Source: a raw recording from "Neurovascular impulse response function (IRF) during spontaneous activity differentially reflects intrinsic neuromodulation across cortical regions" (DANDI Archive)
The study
The authors image the dorsal cortex of awake, head-fixed mice with a wide-field microscope during spontaneous activity, and ask whether the coupling between neuronal activity and blood vessels depends on neuromodulation and arousal, and whether it differs across cortical regions.

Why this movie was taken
It is one of many resting-state recordings, not chosen for what it shows; no stimulus is given. Male Thy1-jRGECO1a mouse with a GRAB-NE sensor. One of two imaged hemispheres, front up, midline at right. Four simultaneous panels, left to right: neuronal calcium (jRGECO1a dF/F), norepinephrine (GRAB-NE dF/F), total hemoglobin change (blood volume), deoxyhemoglobin change; brighter means more. Pixels are smoothed, two frames are averaged into one (about 0.2 s each, 28 s in all), and black is outside the brain mask. Single cells are not resolved; scale not recorded. Vessel outlines or dimming in panels 1-2 can be artefacts; motion and bleaching were not corrected by the preparers of the clip. Recorded separately: whisking is raised at about 7 s and from about 12 to 18 s; pupil diameter is about 0.30 at the start, largest (0.47) at about 15-17 s, then about 0.40 (run median 0.34).

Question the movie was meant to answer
How do calcium, norepinephrine and hemoglobin vary over time and across the cortex, and how do they relate to each other and to arousal?

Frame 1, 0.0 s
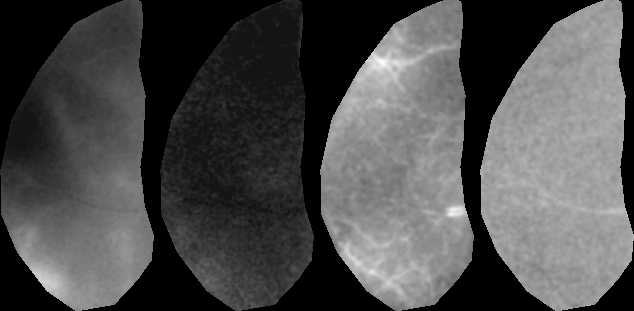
The cortex of this awake mouse is in a quiet, low-arousal state, with norepinephrine low nearly everywhere while calcium activity stays regionally patterned. Pyramidal neurons carrying jRGECO1a report population spiking and dendritic input as calcium. GRAB-NE reports norepinephrine, which locus coeruleus axons release across the whole cortex. Active neurons, with astrocytes and interneurons, normally relax arteriolar smooth muscle, so blood volume rises about a second later and the inflow of oxygenated blood washes out deoxyhemoglobin. Norepinephrine can oppose this by constricting arterioles, and it also changes neuronal excitability; the recording asks how these influences combine as arousal drifts.

At this moment calcium is highest at the posterolateral edge, probably lateral visual or neighbouring association cortex, and lowest in lateral cortex further forward, probably somatosensory. GRAB-NE is dimmest in frontomedial cortex, and the small pupil (0.30) agrees with low noradrenergic tone. Total hemoglobin is raised along branching surface vessels, front and back, suggesting that pial arteries are dilated relative to their baseline. Deoxyhemoglobin is nearly uniform, except along one vessel running to the midline, probably a draining vein; the matching dark line in the calcium panel is likely absorption by its blood, rather than silent neurons.

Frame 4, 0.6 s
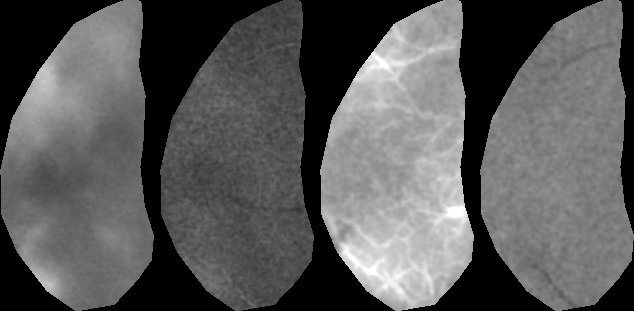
Frontal and lateral cortex swing from a population lull to synchronized activity within about 0.2 s. Low calcium first extends from lateral into frontal cortex. Calcium then rises abruptly along the anterolateral edge, probably somatosensory, and spreads forward and medially, while posterolateral activity declines. With no whisking bout recorded here, this probably resembles a spontaneous down-to-up transition of recurrent cortical networks.

GRAB-NE also brightens broadly, most steeply frontally. A locus coeruleus burst could do this, but the step closely tracks calcium, so residual hemodynamic signal or motion could contribute; the earlier dim patch is therefore weak evidence for low noradrenergic tone.

Blood volume increases, especially in posterior and midline vessels, as deoxyhemoglobin falls everywhere and most along a frontal and a posterior vessel. Oxygenated inflow is probably outpacing consumption. The rise is already under way when anterolateral neurons activate, so it more likely follows earlier activity or a slow vasomotor drift.

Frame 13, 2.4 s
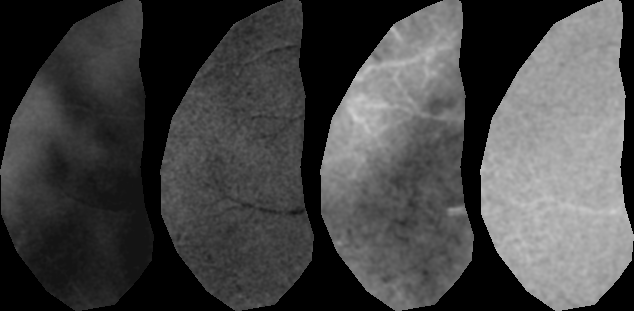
Blood volume now splits along lines that neuronal activity drew about a second earlier, as local neurovascular coupling would predict. Anterolateral neurons first fall briefly quiet with the rest of the cortex near 1.0 s, then fire again from 1.2 s; calcium peaks in the lateral cortex behind them at 1.4 s and anterolaterally and frontally at 1.6 s. It collapses by 2.4 s, posteriorly and medially most, with a lateral remnant. Total hemoglobin falls throughout from its peak at 0.6 s, after posterior activity has faded and while central cortex is quiet, and the loss continues posteriorly and medially. Anterolateral tissue and its branching vessels instead refill from about 1.8 s, so their arterioles are probably dilating.

Deoxyhemoglobin dips slightly further, then climbs throughout, and the posterior vein running to the midline changes from low to high. Oxygenated inflow is probably no longer outpacing consumption, although anterolateral washout may simply lag.

GRAB-NE rises briefly in lateral-central cortex near 1.6 s, then subsides. Noradrenergic constriction could contribute, but central volume was already falling. The vessels reverse contrast in this panel as deoxyhemoglobin reverses, supporting residual hemodynamic contamination.

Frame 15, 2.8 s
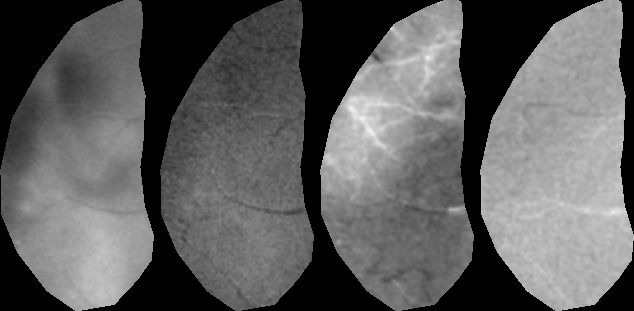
Cortical activity flips its pattern in 0.4 s: posterior cortex activates while the anterolateral neurons that drove the last episode stay quiet. Calcium first rises at 2.6 s in lateral-central cortex and along a band running backward toward the midline, then fills posterior cortex, probably visual and neighbouring medial areas, by 2.8 s. The lateral edge dims, and a frontolateral patch stays low. With no whisking recorded, this probably reflects another spontaneous network transition, with excitation recruiting connected areas.

Blood volume still follows the earlier pattern. Anterolateral vessels keep filling after their neurons have quietened, consistent with slow arteriolar dilation, while posterior volume is still low, though it starts to rise from its 2.4 s minimum as every region begins to fill. Deoxyhemoglobin now falls along a vessel crossing central-frontal cortex, supporting the suggestion that anterolateral washout lagged, but stays high in the posterior vein.

GRAB-NE brightens with calcium, by about 2% over posterior cortex but hardly at all anterolaterally, which argues against a uniform noradrenergic surge. Local norepinephrine, calcium-linked signal from the other indicator, or weak blood absorption where volume is low could each produce this map.

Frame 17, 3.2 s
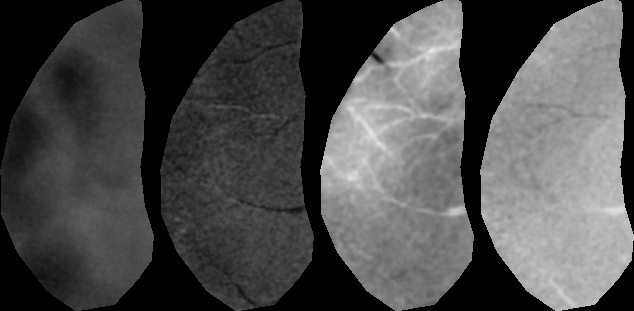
The posterior activation ends almost as quickly as it began, and the cortex falls into a hemisphere-wide lull. Posterolateral neurons quieten first, by 3.0 s, while a band beside posterior medial cortex stays active for about 0.2 s longer. By 3.2 s calcium is low everywhere, deepest in frontolateral, lateral and posterolateral patches. This probably reflects recurrent networks dropping together into a down state; the indicator's decay should make the silencing look slower than it is.

Blood volume keeps recovering in posterior cortex and reaches about its baseline, while anterolateral vessels remain fullest. This recovery started together with the posterior calcium rise at 2.6 s, rather than after it, and all regions filled at once, so a hemisphere-wide dilation probably adds to local coupling. Deoxyhemoglobin falls further in anterolateral cortex and its draining vessel, so washout there is now clear. The lateral part of the posterior vein also clears, but its midline end stays high.

GRAB-NE dims broadly alongside calcium. Noradrenergic release may have waned, but a drop this fast probably includes residual hemodynamic signal, especially since one vessel appears as opposite contrast to deoxyhemoglobin.

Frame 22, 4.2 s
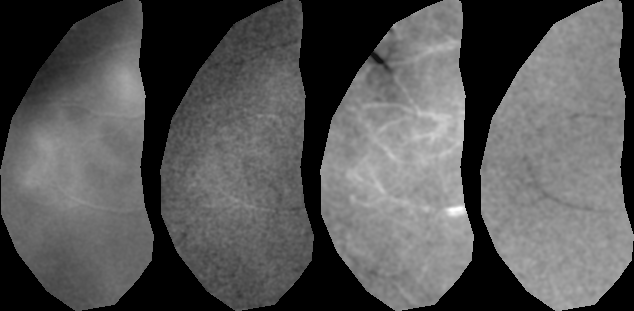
The lull lasts only about 0.2 s before excitation sweeps the cortex again, from lateral to medial. Calcium rises by 3.4 s in a lateral-central patch and a band toward posterior medial cortex, then peaks beside the midline at 3.6 s while lateral neurons stay quiet. That peak fades, and by 4.2 s a frontomedial focus and lateral-central cortex are active. Recurrent excitation through long-range connections probably carries activity between these areas.

Blood volume is redistributing. Frontolateral and anterolateral tissue empties after its neurons' lull, while central-medial cortex, which has been filling since about 2.6 s, is still gaining blood at 4.2 s, 0.6 s after its calcium peak. Its early filling must serve preceding activity or a wider dilation; the midline burst can account only for the later part. Deoxyhemoglobin falls throughout, and the posterior vein turns low to its midline end, so oxygenated inflow now probably outpaces consumption there, mostly serving the 2.8 s activation.

GRAB-NE brightens in the same patch as calcium at 3.4 s, before any comparable hemoglobin change. Residual absorption alone, as suggested earlier, therefore cannot explain it; optical crosstalk, activity-linked autofluorescence or local norepinephrine could.

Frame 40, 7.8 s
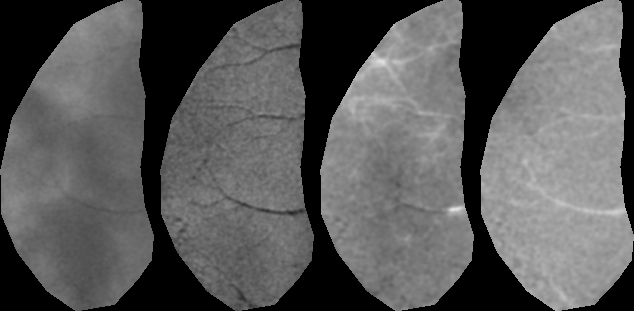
The cortex passes through a deep lull between two activations that reach the whole hemisphere, and its blood supply follows with a delay. Calcium rises nearly everywhere to a peak at 4.6 s, strongest in lateral-central and central-medial cortex and lingering posteriorly to 4.8 s. It then collapses by 5.4 s, deepest anterolaterally, while a medial band recovers by 5.8 s. Frontolateral neurons reactivate by 6.6 s, just before the recorded whisking bout, and a modest rise across all regions follows at 7.4 s, possibly as motor and sensory networks engage.

Blood volume peaks centrally and medially near 4.8 s, then drains almost everywhere, reaching its low near 6.6 s, about a second after the neuronal lull. Arterioles are probably returning to higher tone. Deoxyhemoglobin turns up at 5.6 s and climbs to about 7.2 s, especially in draining veins, so consumption now outpaces inflow. By 7.8 s all regions have refilled, frontolateral vessels most, and frontal veins begin clearing, while the posterior vein stays deoxygenated.

GRAB-NE rises and falls with the 4.6 s activation, then brightens again frontally and medially from 6.0 to 7.2 s. Arousal-linked norepinephrine could contribute and prolong constriction, but volume was already falling at 5.4 s, when GRAB-NE was low, and reduced blood absorption would also brighten the sensor.

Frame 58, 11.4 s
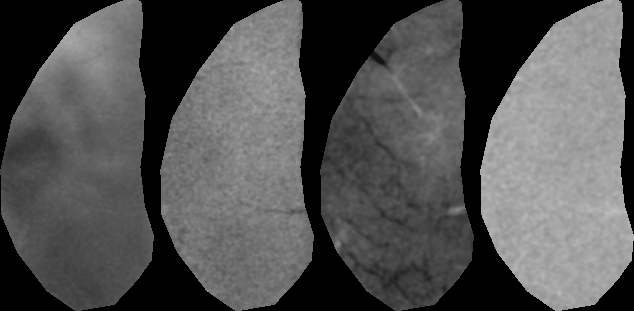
The cortex passes from a brief blood-volume peak into a long fall in which its arteries probably constrict. Total hemoglobin peaks at 8.4 s, about a second after the hemisphere-wide calcium rise, as deoxyhemoglobin falls sharply and washes out of the veins. Calcium meanwhile sinks into a lull, deepest laterally and posteriorly, until about 9.0 s.

By 9.6 s central-medial and posterolateral neurons reactivate, then anterolateral ones at 9.8 s and frontolateral ones at 10.0 s. This activity is modest and short: it is gone from posterior and lateral cortex by about 10.4 s and persists only frontally. Blood volume pauses in its fall from 9.8 to 10.4 s, with a slight anterolateral rebound, then sinks again to 11.4 s, most in lateral and posterior cortex. Branching vessels there lose blood without matching deoxyhemoglobin lines, so they are probably constricting pial arteries; a frontolateral segment joins them by 10.8 s. Deoxyhemoglobin climbs as inflow drops.

The pause and the renewed fall are what local coupling predicts, since the emptiest regions are the ones whose neurons went quiet again. GRAB-NE brightens from about 9.0 s and levels off by 10.0 s, just before the recorded whisking and pupil dilation, so noradrenergic constriction may add to the fall. Reduced blood absorption would also brighten the sensor, although its signal stays level while volume keeps dropping.

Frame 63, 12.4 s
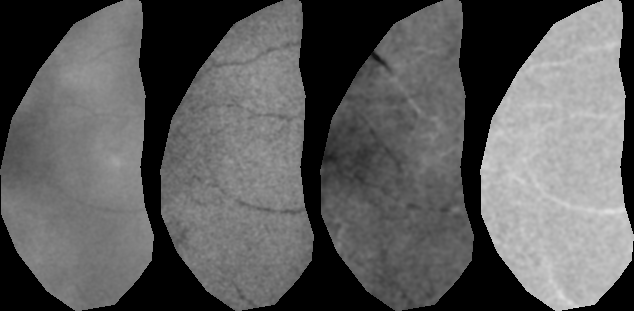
Frontolateral neurons fire a brief burst as the recorded whisking bout begins, while the vessels are still responding to earlier events. Lateral cortex is deeply quiet at 11.6 s. Calcium then rises sharply in a frontolateral focus at 12.0 s, extends backward along lateral cortex by 12.2 s, and gives way by 12.4 s to broader medial and posterior activity with a small central-medial peak. Motor and whisker-sensory networks are probably engaging.

Constriction now eases, first posteriorly: the branching vessels that had lost blood fade back toward baseline from about 11.8 s. Lateral cortex reaches its own minimum at 11.8 s and refills least, so it is left as the emptiest region at 12.4 s. Its neurons have been quiet since about 10.6 s, so local coupling predicts this. Deoxyhemoglobin climbs to about 12.2 s and stands out in frontal, central and posterior veins, probably because the earlier low inflow left blood more deoxygenated as it drained.

GRAB-NE stays broadly level, so uniform noradrenergic constriction alone cannot explain this regional split. Its new dark lines match those veins and are likely absorption.

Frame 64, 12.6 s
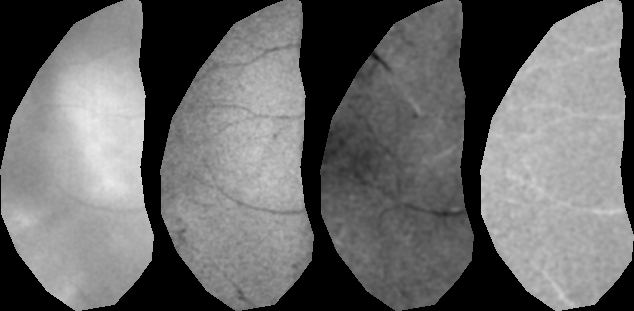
The cortex launches its strongest burst of this whisking bout so far, and the frontal and central-medial neurons drive it. Within 0.2 s the small central-medial peak of 12.4 s becomes a broad band of high calcium, running from frontal cortex back along the midline and ending near the posterior vein. Smaller posterolateral foci light up while lateral cortex lags. The band probably covers motor and limb or trunk sensory areas, engaged together by movement and long-range excitation.

GRAB-NE brightens over much the same territory, by about 1.9% where calcium jumps by 6 to 7%, while blood volume there barely changes. This argues against simple blood absorption and for calcium-linked crosstalk, autofluorescence or local norepinephrine. In a similar two-colour system jRGECO1a supplied about 3 to 9% of the light in the green-sensor channel (PMC11177117); crosstalk of that size would explain only part of this step.

Vessels have not yet answered this burst: lateral-central cortex is still the emptiest. Deoxyhemoglobin drops broadly, too soon for the burst to have caused it, so earlier activity probably contributes. The posterior vein's medial end turns dark in total hemoglobin. It had been fading since about 10.4 s as its deoxyhemoglobin rose, so it is probably carrying a smaller, more deoxygenated volume after the low inflow, though imperfect hemoglobin separation could add.

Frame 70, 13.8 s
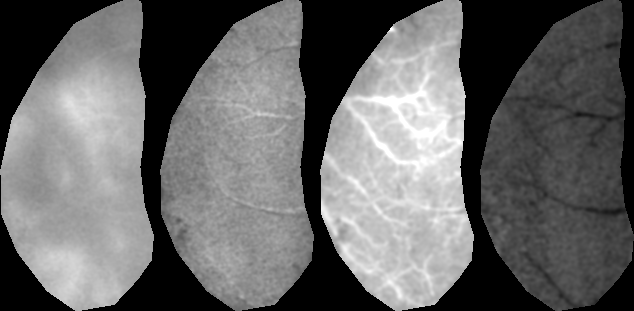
The whisking burst now drives strong functional hyperemia: arteries dilate across the hemisphere, most in the territory where the neurons fired hardest. Branching vessels start filling by 13.0 s, about 0.5 s after the burst, and total hemoglobin climbs steeply to 13.8 s. They have no matching deoxyhemoglobin lines, so they are probably pial arteries. Posterior and lateral branches fill too, beyond the central-medial band; spreading dilation, local activity or arousal-linked vasodilator signals could explain this.

Deoxyhemoglobin falls from about 13.0 s, and the veins turn from high to low by 13.8 s as inflow outpaces consumption. The posterior vein's medial end stays dark in total hemoglobin until about 13.6 s, then fills as the oxygenated blood reaches it.

The calcium band breaks up, with lateral-central and posterolateral foci at 13.0 s and frontal and posterior ones at 13.6 s, but no region returns to rest: calcium stays near 5 to 6.5% across the hemisphere, so drive continues. GRAB-NE dims medially as blood fills, so absorption may mask norepinephrine; any constrictor effect is outweighed for now.

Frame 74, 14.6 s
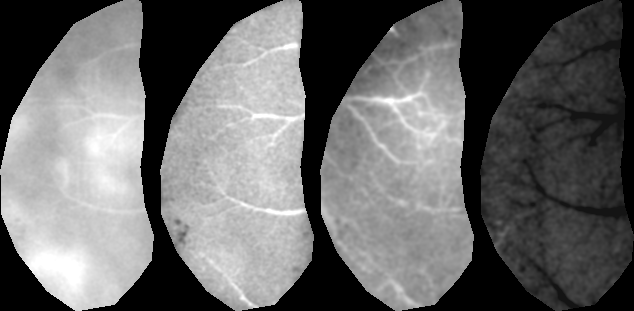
The arterial surge is ending within about a second of its peak, even as neurons fire strongly again during the recorded whisking. Total hemoglobin holds until 14.0 s, then falls frontolaterally, laterally and posteriorly, so arterioles there are probably regaining tone. The central-frontal arterial tree, probably middle cerebral artery branches, narrows but stays fullest, in keeping with the earlier central-medial burst. Deoxyhemoglobin keeps dropping until about 14.4 s and the veins remain clear, because oxygenated blood reaches them after the arteries peak.

Calcium intensifies posterolaterally from 14.0 s and holds a plateau from 14.2 s, while the frontolateral focus gives way to central-medial foci that are still rising at 14.6 s, so the whole hemisphere is more active than during the first burst. Posterior volume falls despite this activity, although dilation may simply not have had time to follow.

GRAB-NE brightens everywhere from 14.2 s, even frontally where calcium stays modest, which favours norepinephrine over crosstalk and fits the approaching pupil peak. Norepinephrine could speed the constriction, but falling blood absorption also brightens the sensor; its bright veins mirror deoxyhemoglobin and are likely residual absorption.

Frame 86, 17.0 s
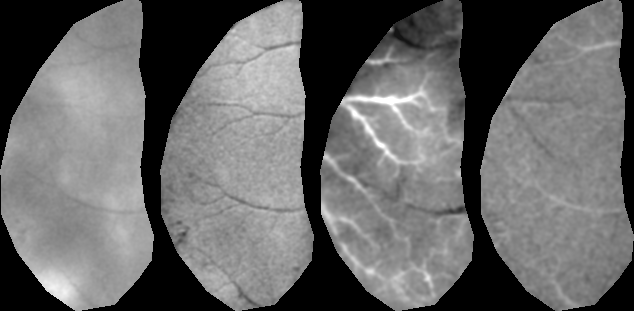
The hemisphere loses blood while its neurons are more active than at any time so far, and only the central-frontal arterial tree and some posterior arteries hold out. Calcium stays high everywhere, with frontal and central-medial bursts on top at 15.4 s and again from 16.2 to 16.6 s; posterolateral activity persists between them. By 17.0 s calcium has fallen to about half its peak but is still well above rest. Total hemoglobin nevertheless drops below baseline by 15.2 s and is lowest near 16.0 to 16.4 s. The frontal pole empties most, although its own calcium also reaches its highest level so far. Local coupling alone predicts filling, so noradrenergic constriction is a strong candidate: GRAB-NE peaks at 15.4 s, near the pupil maximum, and volume recovers from 16.6 s as it dims.

GRAB-NE also follows each calcium burst up and down, and lost blood absorption would brighten it most at the frontal pole, so its height does not measure release directly.

The central-frontal trunks stand out more as the tissue around them empties, and posterior arteries refill from 15.8 s, perhaps dilated by the lasting posterolateral activity. Deoxyhemoglobin climbs back toward baseline and the veins turn from low to slightly high, so washout has ended.

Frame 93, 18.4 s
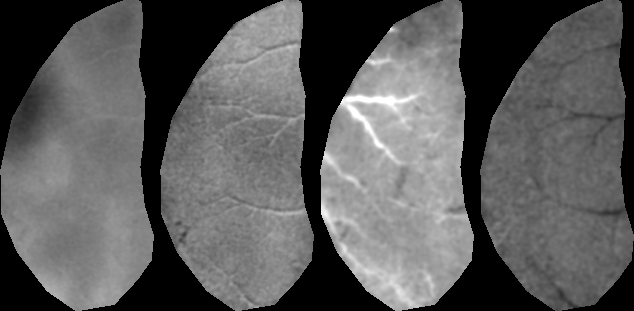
A second wave of functional hyperemia peaks and begins to recede as the cortex leaves its sustained whisking activation. Calcium falls across the hemisphere to about a third of its 17.0 s level by 18.4 s. The central-frontal arterial tree and surrounding tissue fill until about 17.6 s, roughly a second after the frontal and central-medial burst that ended at 16.6 s, in line with local coupling. Every other region fills as well, as GRAB-NE declines, so release from noradrenergic constriction could also contribute. The distal branches then lose blood first while the proximal trunks stay full at 18.4 s, so smaller arteries probably regain tone earlier. Deoxyhemoglobin falls from 17.2 s, and the draining veins turn from high to low as oxygenated blood reaches them.

The frontal pole partly refills while GRAB-NE dims. Waning noradrenergic constriction would explain this, but blood reaching the pole after the burst could too, and greater absorption would itself dim the sensor.

Neurons disengage unevenly: frontal-central calcium flickers up at 17.2 s, posterior activity spreads medially by 18.0 s and then fades, and anterolateral cortex, probably somatosensory, sinks into a deep local lull. Its blood volume has not visibly answered yet.

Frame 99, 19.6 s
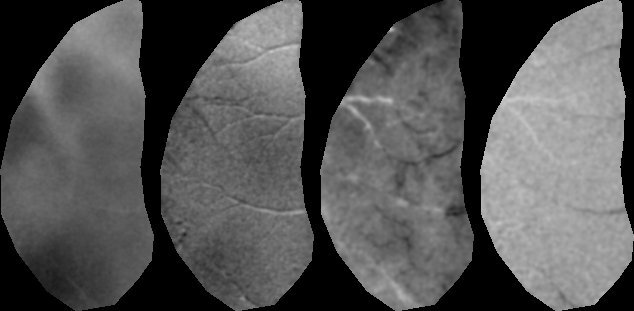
The hyperemia collapses across the hemisphere as arterioles probably regain tone after the whisking bout. Tissue blood volume falls steeply from about 18.8 s in every region, most in frontolateral and anterolateral cortex, while the central-frontal trunks shrink but stay fullest. The anterolateral loss comes about a second after that cortex fell silent, as local coupling predicts. Draining veins briefly stand out in total hemoglobin near 19.2 s while still low in deoxyhemoglobin, as if the last oxygen-rich blood were passing out of the tissue. Deoxyhemoglobin then climbs throughout as inflow drops. The trunks also turn bright in it by 19.6 s, before the veins do, which suggests a dip in arterial oxygen or imperfect hemoglobin separation.

A lateral-central patch of neurons keeps firing until 19.0 s while its neighbours quieten, then falls silent within 0.2 s. Activity shifts forward: the frontal pole becomes active at 19.0 s and an oblique frontolateral band remains by 19.6 s, with a deep posterolateral lull. Lateral volume falls despite the patch's activity, though dilation may still lag.

GRAB-NE dims over most of the hemisphere but holds its level at the frontal pole. Local norepinephrine could aid constriction there, but lost blood absorption probably sustains the signal.

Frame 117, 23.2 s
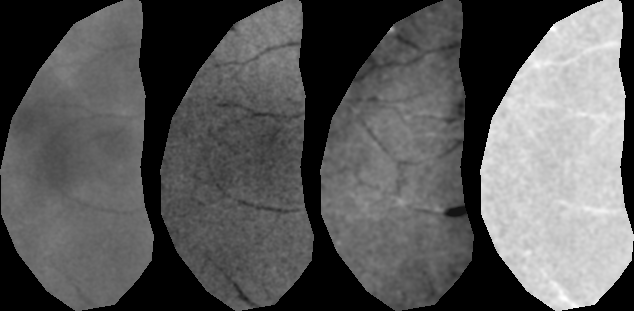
The vasculature completes its recovery from the whisking hyperemia and undershoots, while blood oxygenation swings twice. Blood volume bottoms near 20.0 s, partly rebounds by 20.8 s, dips again with a low at 22.4 s and begins refilling centrally at 23.2 s. The central-frontal trunks lose their excess blood by about 22 s, and an oblique branch falls below baseline, so arterial tone has probably overshot.

Deoxyhemoglobin peaks at 20.4 s across the hemisphere, having risen first along the lateral trunks and reaching the midline-going veins by 20.8 s. It clears by 21.4 s and climbs again to a second peak near 22.7 s, once more trunks before veins. Low inflow would explain the veins; the early trunk signal could be a systemic oxygen dip passing from arteries to veins, or imperfect hemoglobin separation. In other awake mice, second-scale changes in breathing rate change the oxygen level of pial arteries (PMC6893036).

Neurons show only modest shifting activity, lateral and then frontal from 20.2 to 21.4 s and anterolateral at 22.6 s, so local coupling alone probably cannot explain hemisphere-wide swings. GRAB-NE dims centrally but stays higher frontally, so lingering noradrenergic constriction there is possible.

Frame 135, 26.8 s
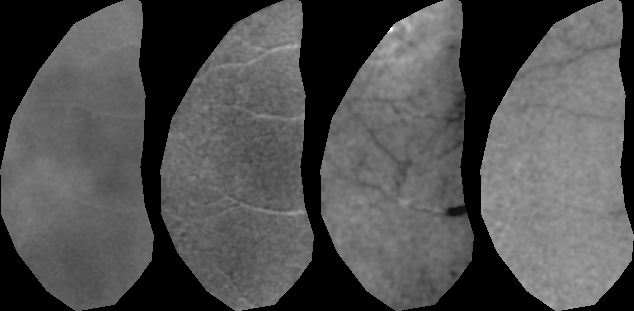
Frontolateral cortex now shows the clearest local neurovascular coupling since whisking ended, on top of a brief refill of the whole hemisphere. Blood volume first rises everywhere, from 23.2 to 23.8 s, and deoxyhemoglobin falls with it, before any large burst could act; relaxing arterial tone after the undershoot probably explains this.

Frontolateral neurons, probably in motor and sensory areas, fire strongly from 23.8 s together with the lateral edge, concentrate into a frontolateral focus that lasts to 25.4 s, and quieten by 25.6 s, while central-medial cortex stays low. Frontal branches begin filling at about 24.6 s, 0.8 s after the burst began, and peak near 26.2 s, about a second after the focus ends; posterior and midline tissue loses volume from 24.4 s. The branches lack matching deoxyhemoglobin lines, so they are probably dilating pial arteries, and they fade by 26.8 s.

Deoxyhemoglobin rebounds by 25.6 s, then falls frontolaterally first, and the frontal veins clear by 26.8 s, as local washout predicts.

GRAB-NE stays higher frontally throughout without preventing dilation, weakening my suggestion of lingering frontal constriction. Its bright veins at 26.8 s mirror low deoxyhemoglobin, so are likely residual absorption.

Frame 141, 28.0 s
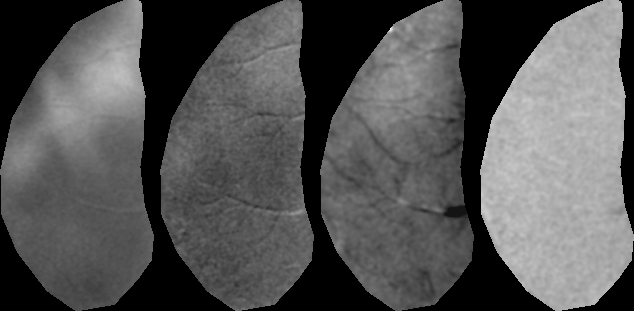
Frontal and lateral cortex fires two bursts while the hemisphere is losing blood and oxygenation. Calcium rises in an oblique frontolateral band at 27.0 s, recruits frontomedial neurons by 27.2 s, peaks frontally at 27.4 s and subsides by 27.6 s. It then returns at 27.8 s, more strongly in frontomedial cortex and along the lateral edge. Posterior cortex stays mostly quiet, so recurrent excitation probably links motor and sensory areas here, without any recorded whisking.

Blood volume falls until about 27.6 s and branching vessels drop further below baseline, probably as arterioles regain tone. Deoxyhemoglobin climbs almost uniformly from 27.2 s and the veins lose their low-deoxyhemoglobin contrast. Since quiet posterior cortex shares this, reduced inflow is likelier than consumption by the bursts. Frontal tissue begins refilling at 27.8 s, consistent with local coupling to the first burst; the later one has had little time to act.

GRAB-NE brightens over the same frontal and lateral territory in the second burst, so calcium-linked crosstalk or local norepinephrine remain possible. Its veins turn dark as deoxyhemoglobin rises, again indicating residual absorption.

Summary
Cortical neurons fire in shifting regional patterns. Arterioles answer locally about 1 s later, raising blood volume, and deoxyhemoglobin falls about 0.4 s after that; norepinephrine may adjust both neurons and vessels. Early in the movie, with a small pupil, calcium alternated between anterolateral and posterior-medial cortex, separated by lulls (3.2 s). A hemisphere-wide activation at 4.6 s gave way to a deep lull near 5.4 s and a volume low near 6.6 s. From 9.2 to 11.4 s blood volume fell, most in lateral and posterior cortex, pausing only during a short reactivation near 10 s. During whisking, a frontal and central-medial burst (12.6 s) opened about 4.5 s of sustained, hemisphere-wide calcium elevation and preceded strong hyperemia by 13.8 s. Yet volume then fell below baseline at 15.2 to 16.6 s, when calcium and GRAB-NE were highest and the pupil largest; the frontal pole emptied most, while the central-frontal arterial tree stayed full. A second hyperemia peaked near 17.6 s as GRAB-NE fell, collapsed by 19.6 s and undershot. Frontolateral firing from 23.8 to 25.4 s was followed by local filling that peaked near 26.2 s; further bursts came at 27.4 and 27.8 s.

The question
Partly answered. Calcium is fast and regional. Relative to the hemisphere average, regional blood volume follows regional calcium by 1.0 to 1.2 s (correlation 0.5 to 0.8), and two other recordings show a similar lag. Across the whole hemisphere, volume follows calcium only weakly, so shared dilation and constriction are superimposed. The clearest exception is 15.2 to 16.6 s; another run of this mouse also shows frontal emptying under high calcium, GRAB-NE and pupil. GRAB-NE resembles calcium frame by frame (correlation 0.89 with no lag) and both are raised with whisking and pupil dilation, as expected if arousal drives both. Its frontal-pole signal tracks pupil best, but blood volume falls there too, which would itself brighten it. Absorption and crosstalk (3 to 9% of the green channel in a similar system, PMC11177117), together with a single main whisking episode, leave norepinephrine's causal role unresolved.

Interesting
1. Anterolateral neurons, probably somatosensory, fell into deep local lulls at 0.0 s, 3.8 s, 5.4 to 5.8 s and 18.4 s, while medial or neighbouring cortex stayed more active. This could be a local off state in an awake animal. I am confident of the pattern, but not of its cause. Laminar electrodes inside and outside the patch, with simultaneous whisker tracking, would test it.

2. As the second hyperemia receded, distal branches lost blood while proximal trunks stayed full (18.4 s). Smaller arteries may regain tone first, or trunks may be easier to detect. My confidence is moderate. Two-photon diameter measurements along a single arterial tree would decide.

3. From 20 to 23 s, deoxyhemoglobin swung twice across the hemisphere (peaks at 20.4 and about 22.7 s) with only modest calcium changes, and lateral trunks changed before midline-going veins. Vasomotion, breathing, which alters pial arterial oxygen in awake mice (PMC6893036), or imperfect hemoglobin separation could produce this. My confidence in any cause is low. Imaging both hemispheres while recording respiration, blood pressure and arterial oxygen would separate these.

